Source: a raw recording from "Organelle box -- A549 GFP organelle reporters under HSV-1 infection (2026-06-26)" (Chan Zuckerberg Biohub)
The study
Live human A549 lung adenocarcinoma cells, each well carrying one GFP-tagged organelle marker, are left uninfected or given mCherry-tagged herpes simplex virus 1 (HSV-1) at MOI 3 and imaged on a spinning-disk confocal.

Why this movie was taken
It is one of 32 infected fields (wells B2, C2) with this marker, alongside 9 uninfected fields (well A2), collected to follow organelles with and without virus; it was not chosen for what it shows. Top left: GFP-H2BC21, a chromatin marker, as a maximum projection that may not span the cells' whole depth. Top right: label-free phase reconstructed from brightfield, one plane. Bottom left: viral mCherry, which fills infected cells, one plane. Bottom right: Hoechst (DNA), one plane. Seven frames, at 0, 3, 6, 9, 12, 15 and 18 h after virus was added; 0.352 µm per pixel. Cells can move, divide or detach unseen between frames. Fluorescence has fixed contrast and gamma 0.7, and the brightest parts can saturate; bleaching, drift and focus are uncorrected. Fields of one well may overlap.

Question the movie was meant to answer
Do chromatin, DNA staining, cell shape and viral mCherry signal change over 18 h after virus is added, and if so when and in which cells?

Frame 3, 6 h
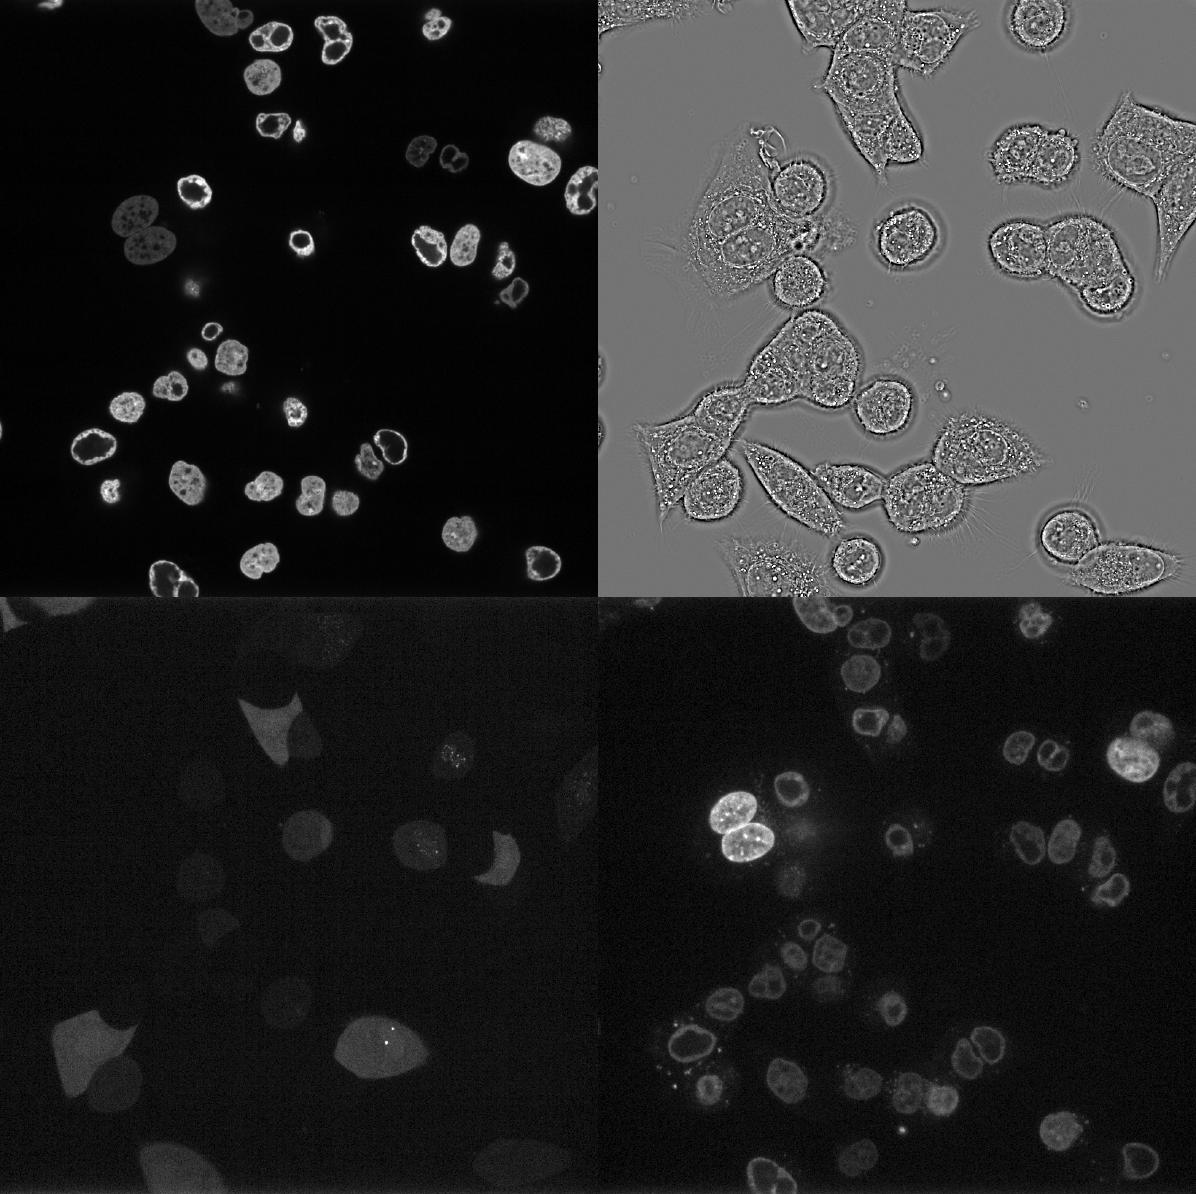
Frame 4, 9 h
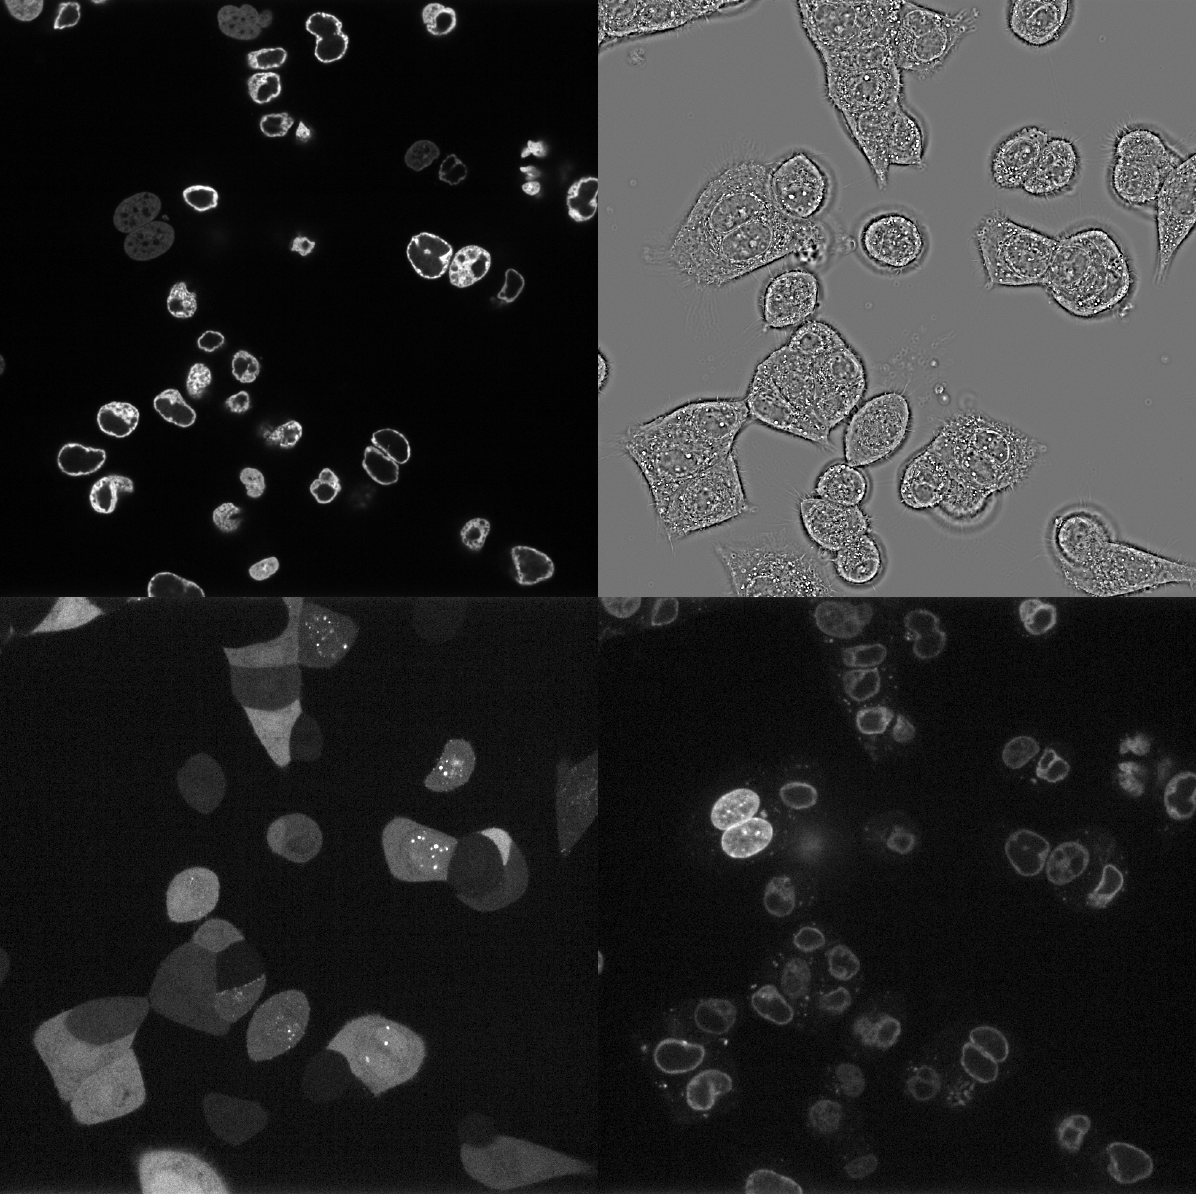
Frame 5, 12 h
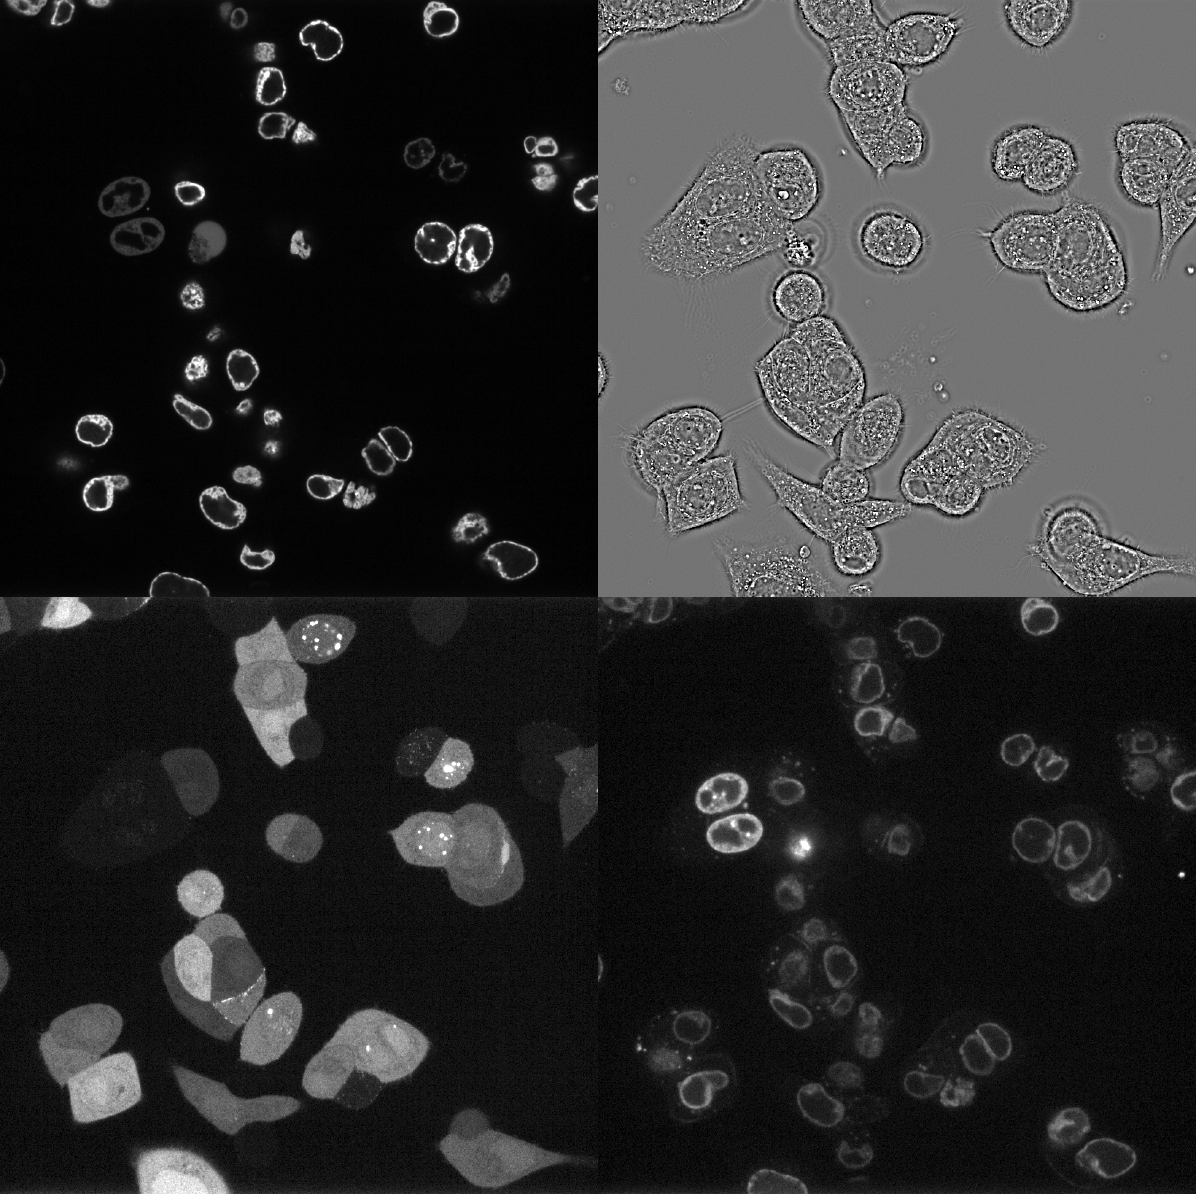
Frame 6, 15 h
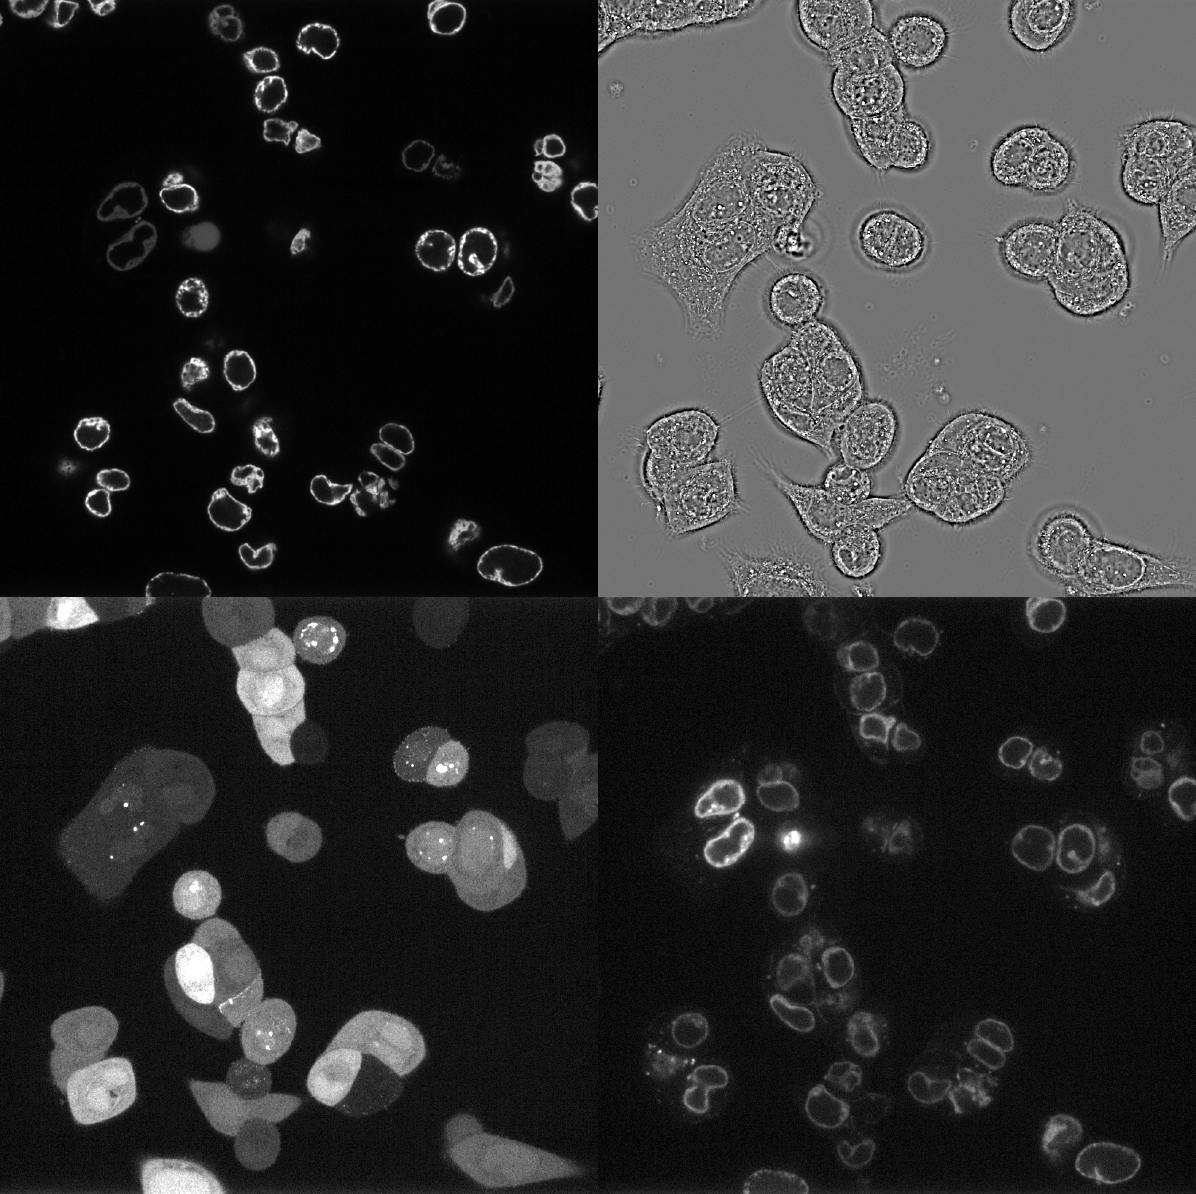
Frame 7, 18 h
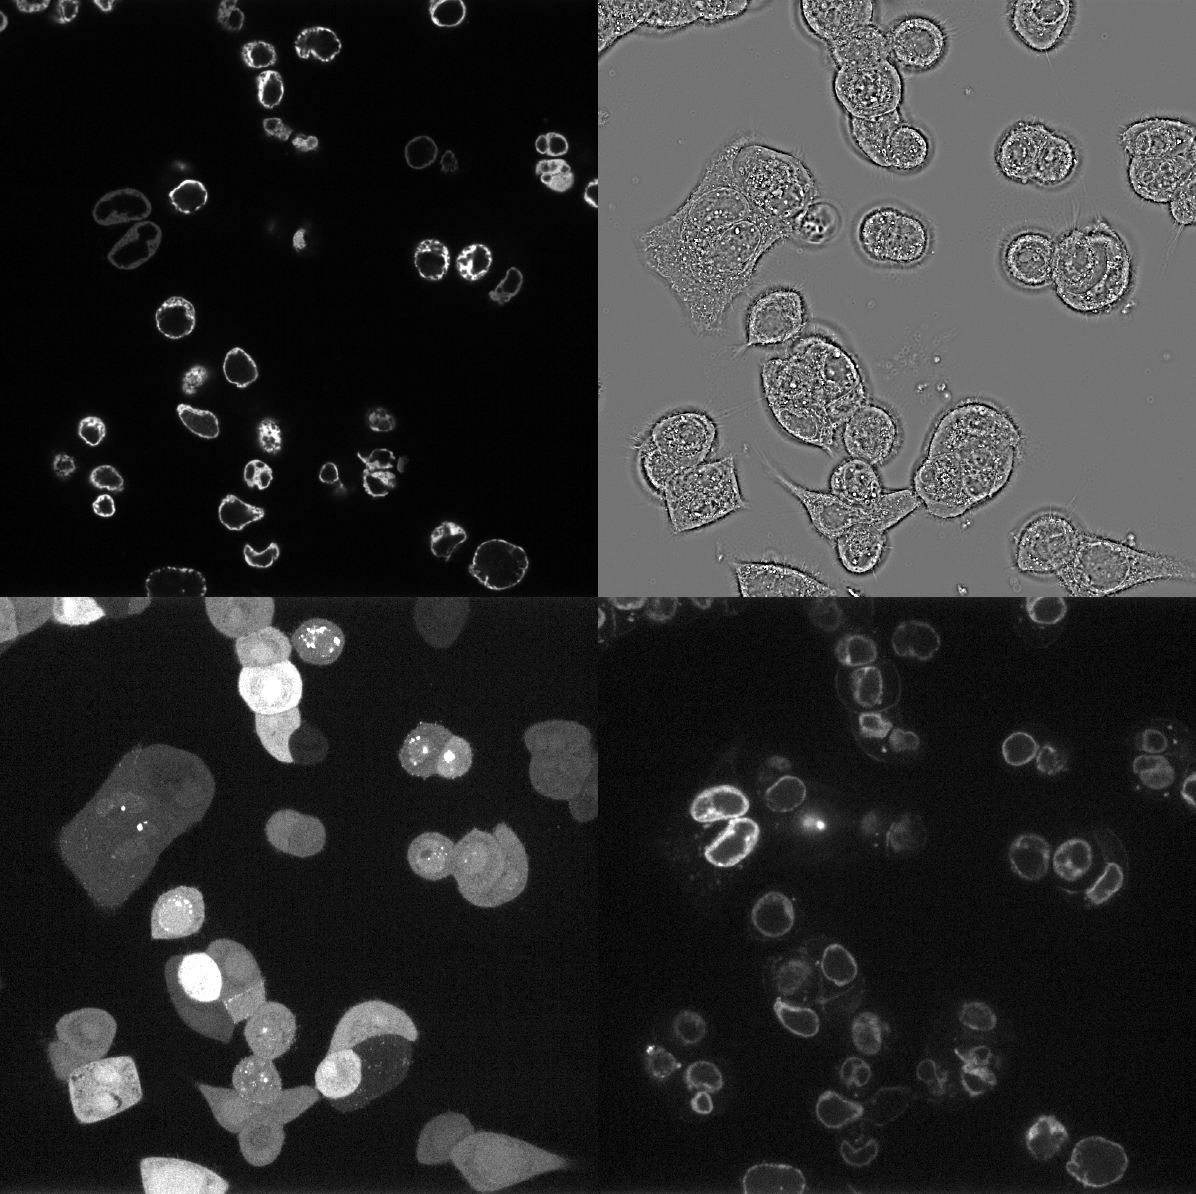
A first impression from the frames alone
A late-infected binucleate cell loses its mCherry step with a compact neighbour, consistent with cell-cell fusion. Seen: at 12 h the large cell is barely above background while the compact cell is clearly brighter, with a sharp boundary. At 15 h both share nearly one level, and at 18 h they still do. The large body brightened greatly while the compact one did not fall, so mixing alone is not enough and ongoing synthesis must contribute. Known: HSV-1 glycoproteins can drive fusion. Inference: the late cell may have received virus, viral proteins or reporter by fusing with an advanced neighbour. Against this, a curved phase contour persists, so matched expression in overlapping cells remains possible.

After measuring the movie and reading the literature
Late-infected cell catches up with brighter neighbour
In one pair of touching herpes-infected cells, the cell that lit up late reached about the same red level as its neighbour within three hours; other pairs do this and then separate again, so the movie cannot show whether these two fused.

No test that would settle fusion can be run on this movie: there is no mCherry z-stack, membrane marker, bleaching or fusion block, and frames are 3 h apart. What follows concerns one pair of cells.

HSV-1-infected A549 cells light up at different times, so touching cells often show sharp mCherry steps. A late, binucleate cell lost its step with a compact neighbour. Seen: at 12 h the large body was 3.7 and the compact one about 22; at 15 h they were about 22 and 24. Nothing relevant is saturated, and other pairs keep crisp steps.

The match was not complete at 15 h: mCherry rose by 28% at the phase contour, and the compact rim was 20% brighter (25.0 against 20.9). By 18 h the rims were equal (30.2, 30.8), no sharp seam was visible, and the phase contour remained. The compact interior was 25% dimmer, and its nucleus (33.1) lay below both large nuclei (39.7, 44.0). That nuclear gap is weak evidence: the large cell's own two nuclei differ by 11-16%.

The rise needs no donor. Of 43 nuclei starting equally low, 27 reached 22 or more within one frame. Nor is a vanishing step diagnostic. Of 87 tracked pairs with at least a 2.5-fold step, 6 fell below 1.25-fold in the next frame; 2 of these clearly regained a sharp step, and 4 were unclear or could not be followed. A third pair, found by eye in field_B_2_13, also crossed and regained a seam.

Against my reading: the focal pair's seam did not return, its rims converged, and the compact cell nearly stalled between 12 and 15 h, as did only 16% of 49 comparable observations. Dilution into a fused partner would produce that. GFP-H2B did not increase in the large nuclei, but bound histone is a poor mixing probe.

Raw-data limits matter. mCherry is a single plane, so overlap can hide a seam, and organelles or thickness can create false differences. My rim, contour and nuclear values are averages over regions placed partly by hand. GFP is a maximum projection and was used only to find nuclei.

Untested inference: ordinary catch-up in separate, overlapping cells (about 60%), fusion (about 35%), or a narrow bridge (about 5%). The cause is undecided.

The data have no paper. The nearest opened work, PMC5671993, reports HSV-1 onset differing by more than 3 h between cells. PMC5962101 calls fusion rare in HSV-1 infection but inducible. Both readings are known kinds of event.

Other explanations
1. Fusion between 12 and 15 h with continued synthesis (about 35%, inferred).
For: the 5-fold step is lost, rims go from 1.20 to 0.98, no seam is seen at 18 h, and the compact cell stalls while the large one rises.
Against: a residual step at 15 h, a persistent contour, a compact interior 25% dimmer, and a compact nucleus 17% below the lower large nucleus at 18 h. Organelle exclusion, nuclear retention and a single optical section could produce all of these except the contour in one cytoplasm, and a contour can outlast a small opening. GFP-H2B: the large nuclei did not gain signal (14.4, 11.9, 12.0), but chromatin-bound H2B need not exchange.

2. A narrow bridge with slow exchange (about 5%, inferred; could be counted as partial fusion). It fits the gradual rim equalisation; nothing shows a bridge.

3. Overlap hiding a seam in one optical plane: compatible with the leading explanation, not separately testable. The compact body's edge spreads over the large cell's footprint.

4. Display, bleaching or saturation artefact (under 2%): background is stable, contrast fixed, and other pairs keep sharp steps in the same frames.

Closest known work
Nearest opened: PMC5671993 (passages). Time-lapse of an mCherry-expressing HSV-1 in Vero cells at MOI 5; onset differs by more than 3 h between cells, with single-cell fluorescence curves. Same: asynchronous onset at high MOI. Different: Vero cells, nuclear-localised mCherry; the passages read do not treat touching pairs.

PMC5962101 (opened, a check, passages): states that cell fusion rarely occurs in HSV-1 infections; wild-type virus forms syncytia with salubrinal, more at higher MOI, suggesting infected cells prefer infected partners; syncytial mutants fuse. Same: fusion between infected cells is known. Different: Vero cells, fixed and stained, not live reporter mixing.

PMC10892784 (not opened): hyperfusogenic gB and cell-cell fusion. PMC10901367 (not opened): heterogeneous single-cell HSV-1 kinetics.

Left as new: only the description of level crossing between touching A549 cells, a consequence of known asynchrony.

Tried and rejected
- Nuclear divergence as strong evidence against fusion (my first draft): weakened. The large cell's own two nuclei differ by 16% and 11%, so only the 18 h difference exceeds that control.
- 'The large body overtook the compact one': withdrawn. The rims are equal at 18 h; only the compact interior is dimmer.
- Total-signal budget: synthesis dominates, so it cannot discriminate.
- GFP-H2B exchange: no gain seen, but a poor probe.
- A suspected precedent in field_C_2_7 near (350,545) never equalised (1.29, 1.28, 1.47, 1.37). A pair at (295,240) in the main movie kept its boundary.
- Automatic pair counts contain binucleate cells and segmentation errors; 4 of the 6 hits in a check were not usable as clear precedents.

